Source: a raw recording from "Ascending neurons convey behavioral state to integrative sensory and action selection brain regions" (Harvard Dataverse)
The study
A screen of ascending neurons, which project from the fly's ventral nerve cord to the brain. Axons were imaged by two-photon microscopy in the neck connective while tethered adult female Drosophila behaved on a spherical treadmill, spontaneously or after CO2 puffs.

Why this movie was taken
One of 50 driver lines, each labelling different neurons; lines are not controls or replicates of each other. Top: side camera, fly facing right, scale unknown. Bottom: simultaneous axon cross-section; cyan is OpGCaMP6f (calcium), red is tdTomato (activity-independent), whitish is both. About 0.16 µm/pixel horizontally; vertical scale unknown. White outlines and magenta numbers (0, 1) are burned-in axon ROI marks. 300 frames at 30 frames/s, 0 to 9.97 s; the two-photon image updates only about 4.3 times/s. No puff is recorded in this excerpt. It is seconds 34-44 of a compressed 150 s composite, picked automatically from fluorescence traces. The panel is noisy and not dF/F, so no visible change does not mean no activity; black or warped margins are inferred to be padding or motion correction.

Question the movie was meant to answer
What does the fly do, and does fluorescence in the marked axons change in relation to its behaviour?

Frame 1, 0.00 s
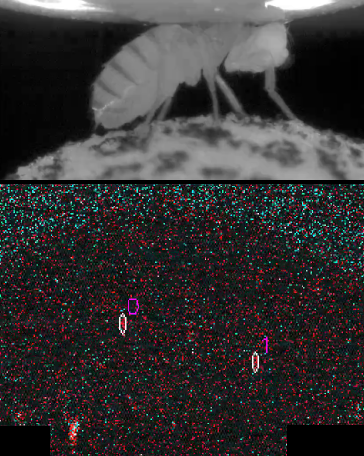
Ascending neurons carry information from the ventral nerve cord, which houses the leg and abdominal motor circuits, up to the brain, so the brain can learn what the body is doing. Their axons pass through the neck connective, where they are imaged here in cross-section. Spiking opens voltage-gated calcium channels, and the calcium that enters brightens OpGCaMP6f, while tdTomato marks the axon whatever its activity and helps separate true calcium changes from tissue motion. Calcium clears slowly, over hundreds of milliseconds or more, so the signal is a smoothed trace of firing. The two marked axons, 0 and 1, are probably a left-right pair of the same cell type. The movie asks whether their calcium follows particular actions.

The tethered fly stands with its visible legs extended to the ball and its abdomen curved down so the tip lies close to the surface. One frame cannot separate quiet standing from a moment within a step. Both marked axons show faint tdTomato and little OpGCaMP6f above the noise, consistent with low calcium but not proof of silence. A brighter, unmarked structure at the edge of the section carries both markers; it may be another labelled process, and its OpGCaMP6f may simply be baseline fluorescence.

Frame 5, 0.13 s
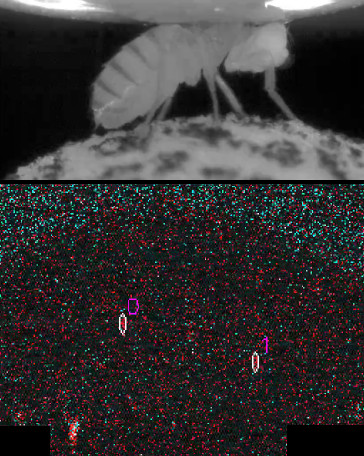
The fly is standing still rather than caught mid-step. Over 0.13 s its visible legs keep the same joint angles and contact points, and the ball's surface pattern does not turn beneath them. Walking flies typically complete a step in roughly a tenth of a second, so a walking animal should have lifted a leg or rotated the ball by now. Standing still is not passive: motor neurons probably keep the leg muscles under steady tension while leg proprioceptors report load and joint angle to the ventral nerve cord. The abdomen also holds its downward curve, with no visible bending or pumping.

The axons offer no new evidence yet. The speckle across the connective repeats exactly, so this is still the same two-photon image, and the unchanged OpGCaMP6f in axons 0 and 1 cannot show whether calcium stayed steady during the pause.

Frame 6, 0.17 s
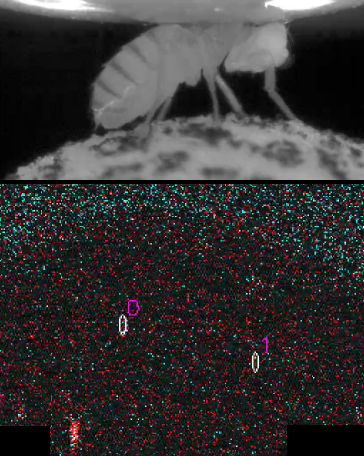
The fly keeps standing, and this first fresh two-photon image of the connective gives no sign that either ascending axon has raised its calcium. OpGCaMP6f stays at the level of the surrounding speckle in axons 0 and 1. A strong burst of spikes would probably begin to lift the signal within one such sample, but weak or tonic firing could stay hidden in this noise, so the pair is best described as showing no detectable response during standing.

tdTomato inside both axons looks fainter than before. Because that marker ignores activity, the drop probably reflects photon noise or a slight shift of the tissue, and it shows how much signal can vary without any change in firing. The unmarked process at the edge now shows less OpGCaMP6f relative to tdTomato, a change too small and brief to read as falling calcium. The legs and abdomen hold their posture and the ball stays still.

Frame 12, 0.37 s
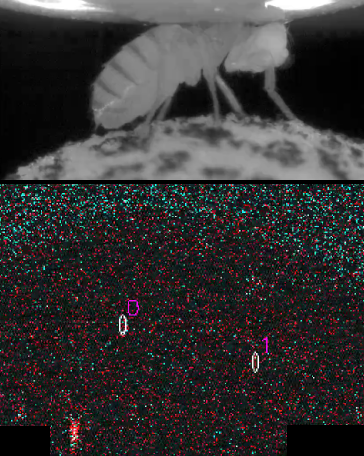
The fly continues its standing pause. Over these 0.2 s no visible leg lifts or slides, the abdomen stays curved, and the ball's pattern stays in place beneath the feet. The stillness has now lasted about 0.37 s, long enough for several walking steps, so this is a held posture rather than a brief gap between steps. In other work on *Drosophila* legs, slow motor neurons fire tonically at rest and produce small, sustained forces, while fast motor neurons are recruited for rapid movements. Slow motor neurons are probably holding these legs against the ball now.

Axons 0 and 1 add nothing on calcium, because the two-photon image is still the one acquired at 0.17 s. Its unchanged OpGCaMP6f is a single sample, not evidence that the axons stayed quiet throughout the pause.

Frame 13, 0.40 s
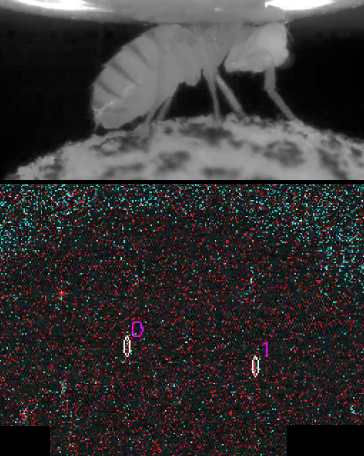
The fly keeps standing, with legs, abdomen and ball unchanged, and the second fresh two-photon image still gives no clear sign of a calcium rise in either ascending axon. OpGCaMP6f inside axons 0 and 1 remains close to the background speckle. With two separate samples during the pause, strong sustained firing is somewhat less likely, though weak firing could still be hidden.

What changed is where the axons are marked: axon 0's outline sits well away from its previous position, while axon 1's has shifted only slightly. The bright unmarked process at the edge has also largely lost its tdTomato, which activity cannot explain, so it has probably left the imaging plane or field. The connective may have shifted or deformed, perhaps pushed by gut or neck movements that the side camera cannot see. Alternatively, the outline for axon 0 may simply have been misplaced on such a faint axon, so its fluorescence should be compared across these images with caution.

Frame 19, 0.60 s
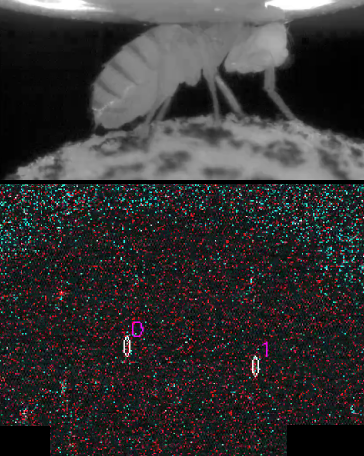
The fly holds the same stance, now for about 0.6 s. No visible leg lifts or slips, the abdomen keeps its downward curve, and the ball stays still beneath the feet. With posture this constant, the ventral nerve cord probably receives a steady report of load and joint angle from the legs, with none of the rhythmic feedback that stepping would produce. In the wider screen, many ascending neurons were found to encode whole behaviours such as walking rather than single joint movements. If this pair is of that kind, little change would be expected during an unbroken pause, which makes it a useful baseline for any later movement.

Axons 0 and 1 cannot test that here, because the connective image is still the one acquired at 0.40 s. Their unchanged OpGCaMP6f therefore adds no new sample of calcium.

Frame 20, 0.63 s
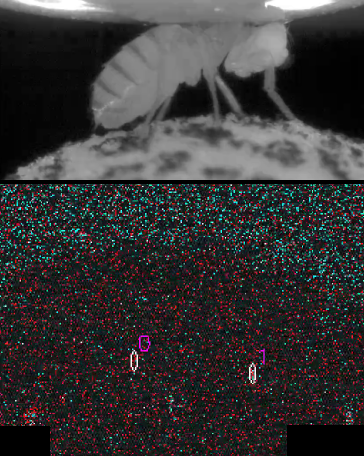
The fly is still standing, and a third fresh image of the connective again shows no clear calcium rise in either ascending axon. Axons 0 and 1 contain some tdTomato and a few OpGCaMP6f-bright pixels, no more than the surrounding speckle. Three samples now agree across the pause, which makes strong, sustained firing less likely but leaves room for weak or tonic firing.

The connective itself probably moved. Both axon outlines shift the same way along the section's vertical axis, and they sit about 2 µm closer together horizontally, which suggests some deformation as well as displacement. The bright unmarked process at the edge is now absent in both markers, and only a fainter neighbour at the margin remains, so the bright process is probably still out of the imaging plane or field. OpGCaMP6f-channel signal also spreads farther inward from the opposite edge, but it is diffuse and lies away from the axons, so background or tissue motion explains it better than firing by this pair. With the legs, abdomen and ball still, any movement of the connective would have to come from something the side camera misses, perhaps the gut or neck muscles.

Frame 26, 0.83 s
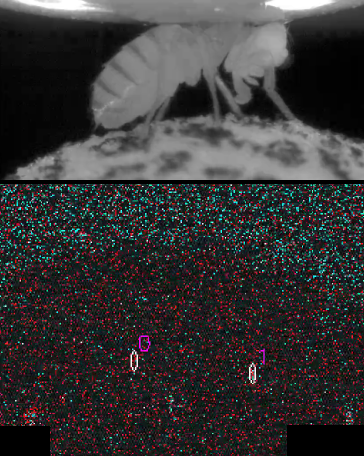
The fly breaks its stillness by extending its proboscis, while its legs stay planted and the ball stays still. The mouthparts start to emerge by 0.67 s and push steadily downward through 0.83 s, exposing what are probably the maxillary palps, but the tip does not appear to reach the ball. In other work, motor neurons in the brain's subesophageal zone drive this movement by recruiting muscles that swing out the rostrum and unfold the haustellum. Taste input can trigger it, including from the legs, but no food or stimulus is visible, so it may be spontaneous.

Because the command arises in the brain, an ascending neuron would need descending signals or sensory feedback to report it. Axons 0 and 1 cannot yet reveal such a response, since the connective image still dates from 0.63 s, before visible extension. Proboscis muscles and associated neck or gut movements could also shift the connective, so tdTomato will matter in the next images.

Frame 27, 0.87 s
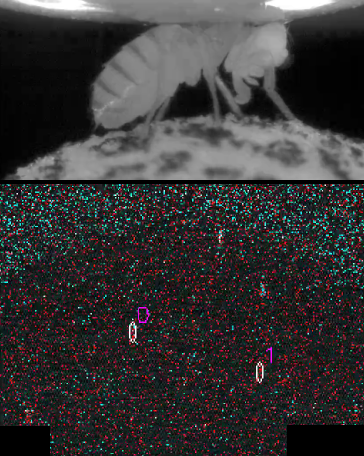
The fly holds its proboscis out, with no further extension since 0.83 s, and the first fresh connective image since the movement began shows no clear calcium rise in either ascending axon. OpGCaMP6f inside axons 0 and 1 is still only a few bright pixels, with some tdTomato. Roughly 0.2 s into the extension, a strong response might have begun to show, but a weak or delayed one could not be excluded from one sample.

The connective has probably moved. Axon 0's outline shifts far along the vertical axis while axon 1's moves mainly sideways, leaving the two just over 1 µm farther apart horizontally. Two small unmarked spots appear well away from both axons. The upper one carries both markers, so it is probably a process that entered the plane rather than one that began firing; the other is richer in OpGCaMP6f, but too faint to call active. The bright edge process remains absent, as it was before the mouthparts emerged. Proboscis muscles may be pulling on the neck tissue, although similar shifts occurred before the extension. The legs stay planted.

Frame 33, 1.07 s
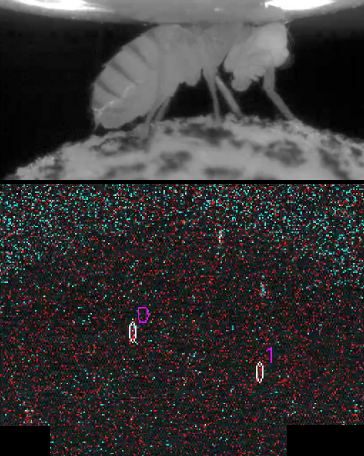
The fly retracts its proboscis and returns to quiet standing, completing one extension that touched nothing visible. The mouthparts stay out until about 0.97 s, then shorten through 1.00 and 1.03 s and lie nearly folded under the head by 1.07 s. Extension took at least 0.16 s, whereas most of this withdrawal takes about 0.1 s. Separate muscles extend and retract the proboscis, so motor neurons in the brain probably switched from driving extensors to driving retractors, with joint elasticity perhaps helping. Without food contact to sustain feeding, a brief, spontaneous movement remains plausible. The legs and abdomen keep their posture.

In the wider screen, one ascending neuron type accumulated activity over repeated proboscis extensions, so a single cycle might barely affect such a cell. Whether this pair is of that kind is unknown: the connective image still dates from 0.87 s, while the proboscis was out, and cannot show any response to retraction.

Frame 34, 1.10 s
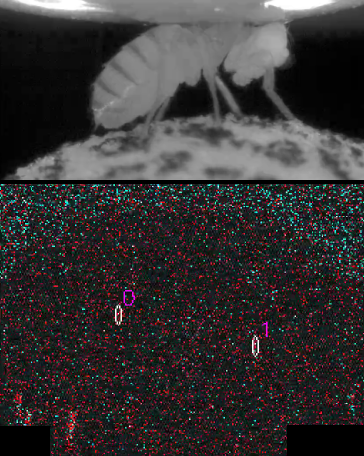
The fly finishes folding its proboscis, and the first connective image after retraction still shows no clear calcium rise in either ascending axon. The last protruding mouthparts draw in beneath the head while the legs and ball stay still. Axons 0 and 1 contain some tdTomato and only one or two pixels bright in both markers, no more than the speckle. Because calcium clears slowly, a strong response to the extension should probably still be visible now, so the pair probably did not respond strongly to this single cycle. A weak signal could still be hidden.

The connective has moved again: both outlines shift the same way vertically, the two unmarked spots disappear, and the bright edge process returns with both markers. That process had gone missing by 0.63 s, before the proboscis was clearly out, so its absence does not follow the extension closely; gut or neck movements could displace the tissue just as well. Its return in both markers probably reflects re-entry into the imaging plane rather than firing.

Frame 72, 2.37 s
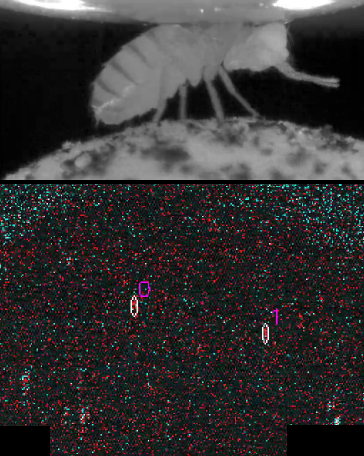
The fly switches from standing to forward stepping. It keeps the same stance, with its proboscis folded, until about 1.7 s, when the ball starts turning toward the abdomen. A foreleg swings off the ball by 1.83 s and reaches forward while the other stays planted under the head. From about 2.0 to 2.25 s the ball's pattern slips mostly sideways, which fits a sidestep or turn, and then it rolls toward the abdomen again. Leg circuits are therefore driving stance rearward, as in forward walking, but gently. By 2.37 s both forelegs are off the ball and held out together, which could be a brief rub or a shared reach. In other work, slow leg motor neurons fire at rest and faster ones are recruited for larger forces (PMC7347388), so fast motor neurons were probably added to the tonic standing drive.

Axons 0 and 1 show slightly more OpGCaMP6f at 1.80–2.03 s, but both are back at their standing level at 2.27 s, although stepping continues. tdTomato in axon 0 stays near its standing level. A strong response to movement onset is therefore less likely, but a weak or slow one remains possible.

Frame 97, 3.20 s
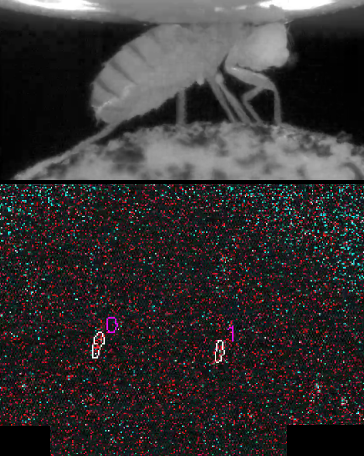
The fly repositions its legs and brings its forelegs back to the ball. The forelegs separate by 2.50 s and reach forward in the air. One is planted by 2.80 s, while the other keeps moving in front until both are bent beneath the head at 3.20 s and a hindleg stretches behind the abdomen. Because the forelegs reach apart and land separately, sustained rubbing is unlikely. After 2.50 s the ball turns only in small nudges, so the fly is probably searching for footholds or adjusting its stance rather than walking steadily. Load sensors in each landing leg probably signal contact to the ventral nerve cord and help end the reach.

Axons 0 and 1 contain tdTomato but show no clear OpGCaMP6f rise, so any response to these movements is weak or hidden. Both outlines shift sideways by about 6–7 µm between 3.07 and 3.20 s and become larger and slanted, so the connective probably moved and deformed as the fly changed posture. The edge process strong in tdTomato at 2.80 s then fades, consistent with leaving the imaging plane.

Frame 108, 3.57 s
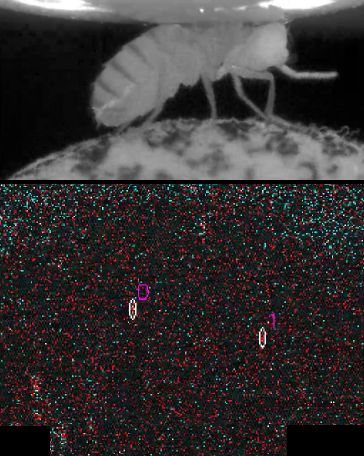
The fly gathers its legs and then launches a forward step. The trailing hindleg comes in from behind the abdomen by about 3.40 s, another leg swings beneath the abdomen, and a foreleg flexes under the head by 3.43 s. The ball jerks back and forth for a moment, then rolls fast toward the abdomen from 3.50 s, several times faster than in the earlier stepping. Over the same frames a foreleg swings up and straightens in front of the head by 3.57 s. Stance legs are therefore pushing rearward while this foreleg swings ahead, the pattern of forward walking. So fast a swing probably recruits fast leg motor neurons, and load sensors in the foreleg will stay unloaded until it lands.

The newest connective image, first seen at 3.43 s, precedes the fast push and so only tests the slower leg movements. tdTomato marks both axons, without a clear OpGCaMP6f rise. Both outlines move the same way sideways by about 5–7 µm, while a process carrying both markers appears at the edge they moved away from. This fits tissue displacement during the posture change, rather than that process starting to fire.

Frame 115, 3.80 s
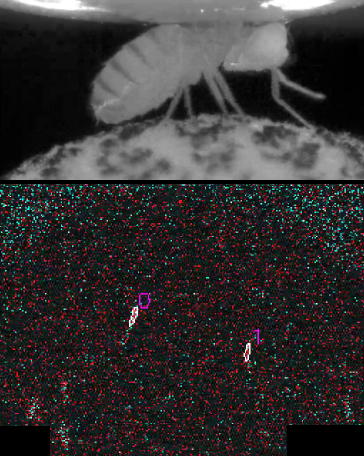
The fly completes the forward step, comes to a stop, and then steps backward. By 3.60 s the raised foreleg has landed ahead, and the ball keeps rolling toward the abdomen while slowing to a halt near 3.70 s. It then reverses. A middle leg lifts and lands farther rearward by 3.77 s, while the ball's pattern moves quickly headward under the planted legs. By 3.80 s one foreleg is in the air again. Leg motor circuits are probably now running swing rearward and stance forward, the reverse of forward walking. In other work, a pair of descending neurons from the brain can drive such backward walking (PMC6197219), though nothing here shows which cells commanded it.

The connective image first seen at 3.67 s predates the backward step and covers at most the forward push. A short streak with OpGCaMP6f and some tdTomato trails from axon 0, the first hint of signal there. However, both outlines are slanted and lie about 2.5 µm closer together horizontally, tdTomato inside them is also brighter, and edge processes carrying both markers appear, so tissue distortion could explain it as well as rising calcium.

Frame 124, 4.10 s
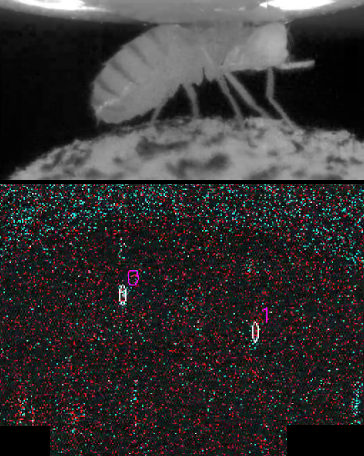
The fly reverses from backward stepping to forward walking. The ball keeps turning headward until about 3.87 s, then starts turning toward the abdomen, fastest between 4.00 and 4.10 s. One planted foreleg is carried rearward with the ball, as expected of forward stance, while the other reaches ahead and is held nearly horizontal in front of the head at 4.07–4.10 s. The change takes less than a tenth of a second, so descending commands from the brain probably switched the leg circuits' swing and stance directions. A brief corrective step followed by resumed walking would look similar.

The connective image first seen at 3.90 s captures the reversal at best, not the faster forward walking. Axon 0 holds more OpGCaMP6f than in any image during standing, with tdTomato near its standing level, while axon 1 shows mainly tdTomato. The streak trailing axon 0 is gone, both outlines are upright again and they sit about 3 µm farther apart horizontally. Distortion therefore explains the streak's shape, but axon 0's extra OpGCaMP6f in an undistorted outline is a first sign that its calcium may be rising. One noisy sample cannot settle it.

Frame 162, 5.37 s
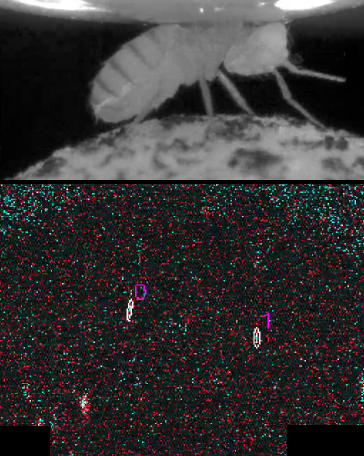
The fly takes another forward step or two, pauses, then starts walking forward again, while calcium in axon 0 probably stays above its standing level. The raised foreleg is still out ahead at 4.30 s, but both forelegs are on the ball by 4.53 s. The stance then holds through 4.73 s, with the ball only creeping slightly headward. At 4.93 s a leg has lifted beneath the thorax. By 5.17 s a hindleg trails behind the abdomen and both forelegs are airborne; by 5.37 s one foreleg has landed and the hindleg is back near the ball. The ball now turns slowly toward the abdomen, so leg circuits are again driving stance rearward. Two airborne forelegs depart from the left-right alternation typical of steady walking, probably because coordination is still being established.

Axon 0 carries several times more OpGCaMP6f above background than during the opening stand, whereas its tdTomato averages only slightly more. Its OpGCaMP6f is lowest late in the pause, at 4.83 s, and higher again with stepping at 5.07 and 5.30 s, but tdTomato rises with it at 5.30 s as the outline slants, so this smaller change could be motion. Axon 1 varies from image to image with no lasting rise.

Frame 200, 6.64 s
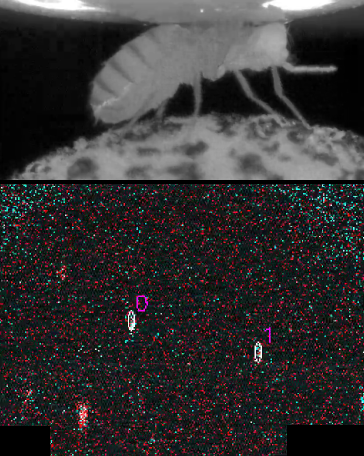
The fly walks forward quickly, stops, steps backward, then turns forward again, and axon 0 gives its clearest signal so far. The ball rolls fast toward the abdomen from about 5.5 to 5.75 s as the raised foreleg comes down. With both forelegs planted at 5.80–6.00 s it creeps slightly headward. A foreleg lifts at 6.13 s and the ball turns headward until about 6.33 s, a backward step; from 6.40 to 6.64 s it rolls toward the abdomen again, carrying the middle-leg pattern of forward stance, while a foreleg stays out ahead. Leg circuits probably swapped their swing and stance directions twice within half a second.

Axon 0's OpGCaMP6f is high in every image from 5.54 to 6.47 s, roughly five times its standing level above background, while its tdTomato averages little more than in standing and is at its standing level at 6.24 s, when OpGCaMP6f is strong. The tissue does shift, but the bright edge process keeps a nearly steady balance of the two markers from 6.00 s on. A sustained calcium rise in axon 0 therefore explains this better than displacement. It spans forward, still and backward moments, as slow calcium clearance would allow. Axon 1 shows only isolated bright images.

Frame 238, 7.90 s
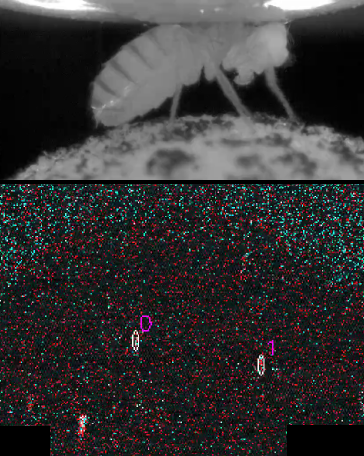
The fly makes a backward bout, glides to a stop and lowers its forelegs, then begins a second proboscis extension, while axon 0's calcium falls. The ball reverses at about 6.67 s and turns headward, fastest near 6.8 s, slowing smoothly to a halt by about 7.13 s. One foreleg lifts to head height at 6.84 s and both are airborne by 6.97 s, so the other legs carry the body. The forelegs then descend over about 0.7 s, reaching the ball around 7.70 s. This is far slower than a walking swing, so graded, slow motor neuron control is likely. With the stance fixed, the mouthparts bulge slightly at 7.70 s and clearly emerge by 7.90 s without reaching the ball, perhaps spontaneously as before.

Axon 0's OpGCaMP6f drops step by step at 6.70, 6.94 and 7.17 s, back to its standing level, over the few hundred milliseconds expected of calcium clearance. Its tdTomato dips at 6.94 s but recovers at 7.17 s, and the edge process is bright then too, so leaving the plane does not explain the low OpGCaMP6f. A small return at 7.67–7.87 s comes partly with brighter tdTomato and remains ambiguous. Axon 1 stays mainly tdTomato-marked.

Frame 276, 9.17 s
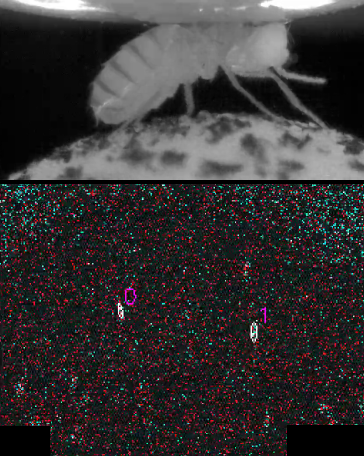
The fly starts walking forward while its proboscis is still out, then retracts it and keeps changing direction. The ball begins turning toward the abdomen at about 8.0 s. At 8.10 s the forelegs reach forward close together as the mouthparts reach their fullest extension, so the brain's proboscis motor circuits and the nerve cord's leg circuits are active together. The mouthparts are folded by 8.24 s, the ball's forward roll peaks around then, and both forelegs are down by 8.34 s. The ball then turns headward from about 8.43 to 8.63 s with a foreleg airborne, rolls toward the abdomen at 8.80–9.00 s, the fastest stretch so far, and turns headward again by 9.17 s. Leg circuits are probably switching between forward and backward stepping every few hundred milliseconds.

Axon 0's OpGCaMP6f is again above its standing level at 8.10, 8.34 and 8.57 s, which fits renewed calcium entry with walking but is weaker and less steady than around 6 s. At 8.80 s both markers are faint, so the axon has probably slipped out of its outline, and at 9.04 s both are bright inside a small, slanted one; neither image reports calcium. The edge process stays bright during the fuller extension, so proboscis movement does not displace it.

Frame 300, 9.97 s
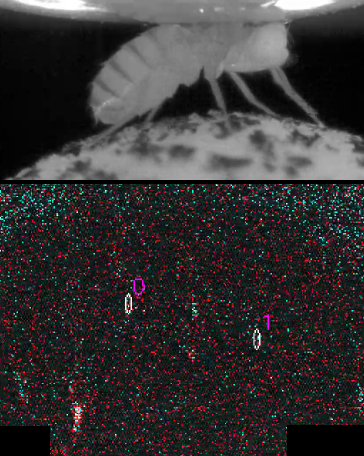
The fly steps backward, reverses to forward stepping, then settles its forelegs on the ball with a slow backward drift. The ball turns headward until about 9.43 s, carrying a middle leg's foot with it, then returns toward the abdomen, fastest between 9.57 and 9.70 s. Leg circuits therefore probably swap their swing and stance directions, as at 3.9 s. The ball stops near 9.83 s and then creeps headward to the end. The forelegs are still lowering at 9.84 s and down by 9.97 s.

Both axons hold pixels with both markers at 9.30–9.44 s, during backward stepping, but little OpGCaMP6f by 9.57 s. It reappears in axon 0 alone at 9.84 s and is gone by 9.97 s. An edge process vanishes and returns in both markers over the same images, so displacement explains this flicker better than calcium, which usually clears more slowly. Across the excerpt, axon 0's OpGCaMP6f is low during the opening stand and the early, slow stepping, rises and stays up through the brisk stepping from about 3.9 to 6.5 s, falls to its standing level as the fly halts near 7.1 s, and is higher again, less steadily, once walking resumes. Axon 1 shows no comparable sustained change, though weak encoding could be hidden in the noise.

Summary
Ascending neurons carry reports of body movement and state from the ventral nerve cord to the brain. Spiking in their axons admits calcium and brightens OpGCaMP6f, while tdTomato ignores activity and so helps expose tissue motion. The fly stood still until about 0.63 s, probably held by tonic leg motor drive. It then extended its proboscis, touching nothing visible, and had nearly folded it by 1.10 s with its legs still planted. Slow forward stepping began at about 1.7 s, followed by foreleg reaching and stance adjustments. Brisk forward steps started at about 3.5 s, interrupted by backward steps (3.7–3.87 s), a pause near 4.6–4.9 s and a stop near 5.8–6.0 s. After a last backward bout the fly halted at about 7.1 s, lowered its raised forelegs and extended its proboscis again at about 7.7–8.2 s. It resumed walking at about 8.0 s, alternating forward and backward until 9.97 s. Axon 0's OpGCaMP6f was low at rest and rose with brisk stepping, while axon 1 showed no sustained change and the connective repeatedly shifted.

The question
The movie answers this partly. The behaviour is clear: standing, two proboscis extensions, and forward and backward stepping. Axon 0's fluorescence changes with it. Its OpGCaMP6f averages several times its standing level above background during brisk stepping (about 3.9–6.5 s), falls stepwise to the standing level as the fly halts (6.7–7.2 s), and is higher again, less steadily, after walking resumes. Its tdTomato does not change in parallel on average, and the edge process keeps nearly the same balance of markers, so displacement alone does not explain it. The slow stepping before 3.5 s and the first proboscis extension brought no clear rise. Axon 1 shows only scattered bright images, often with tdTomato. Axon 0 probably reports walking or its vigour, but this is one short, noisy, compressed excerpt without dF/F, and single images are unreliable.

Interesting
First, axon 0 but not clearly axon 1 brightens with brisk stepping, and not with the early slow stepping. The cell could encode walking speed, forward walking or arousal, or axon 1 could simply be noisier. Confidence is moderate for axon 0 and low for the difference. Longer dF/F traces regressed on ball speed and direction, in both axons, would test this.

Second, the ball reverses rapidly between backward and forward turning, at about 3.7, 3.87, 6.4, 6.67, 9.0 and 9.43 s. The brain may be switching descending commands, or the fly may be making brief corrective steps. I am fairly sure of the reversals but not of their cause. Tracking every leg from several cameras while silencing backward-walking descending neurons would test this.

Third, the marked axons shift and the edge process disappears even during standing (0.40–0.63 s). Gut, neck or haemolymph movement could be displacing the connective, though misplaced outlines could explain part of it. Confidence is moderate that some tissue moves, low on why. Faster volumetric tdTomato imaging with simultaneous gut and neck imaging would test this.

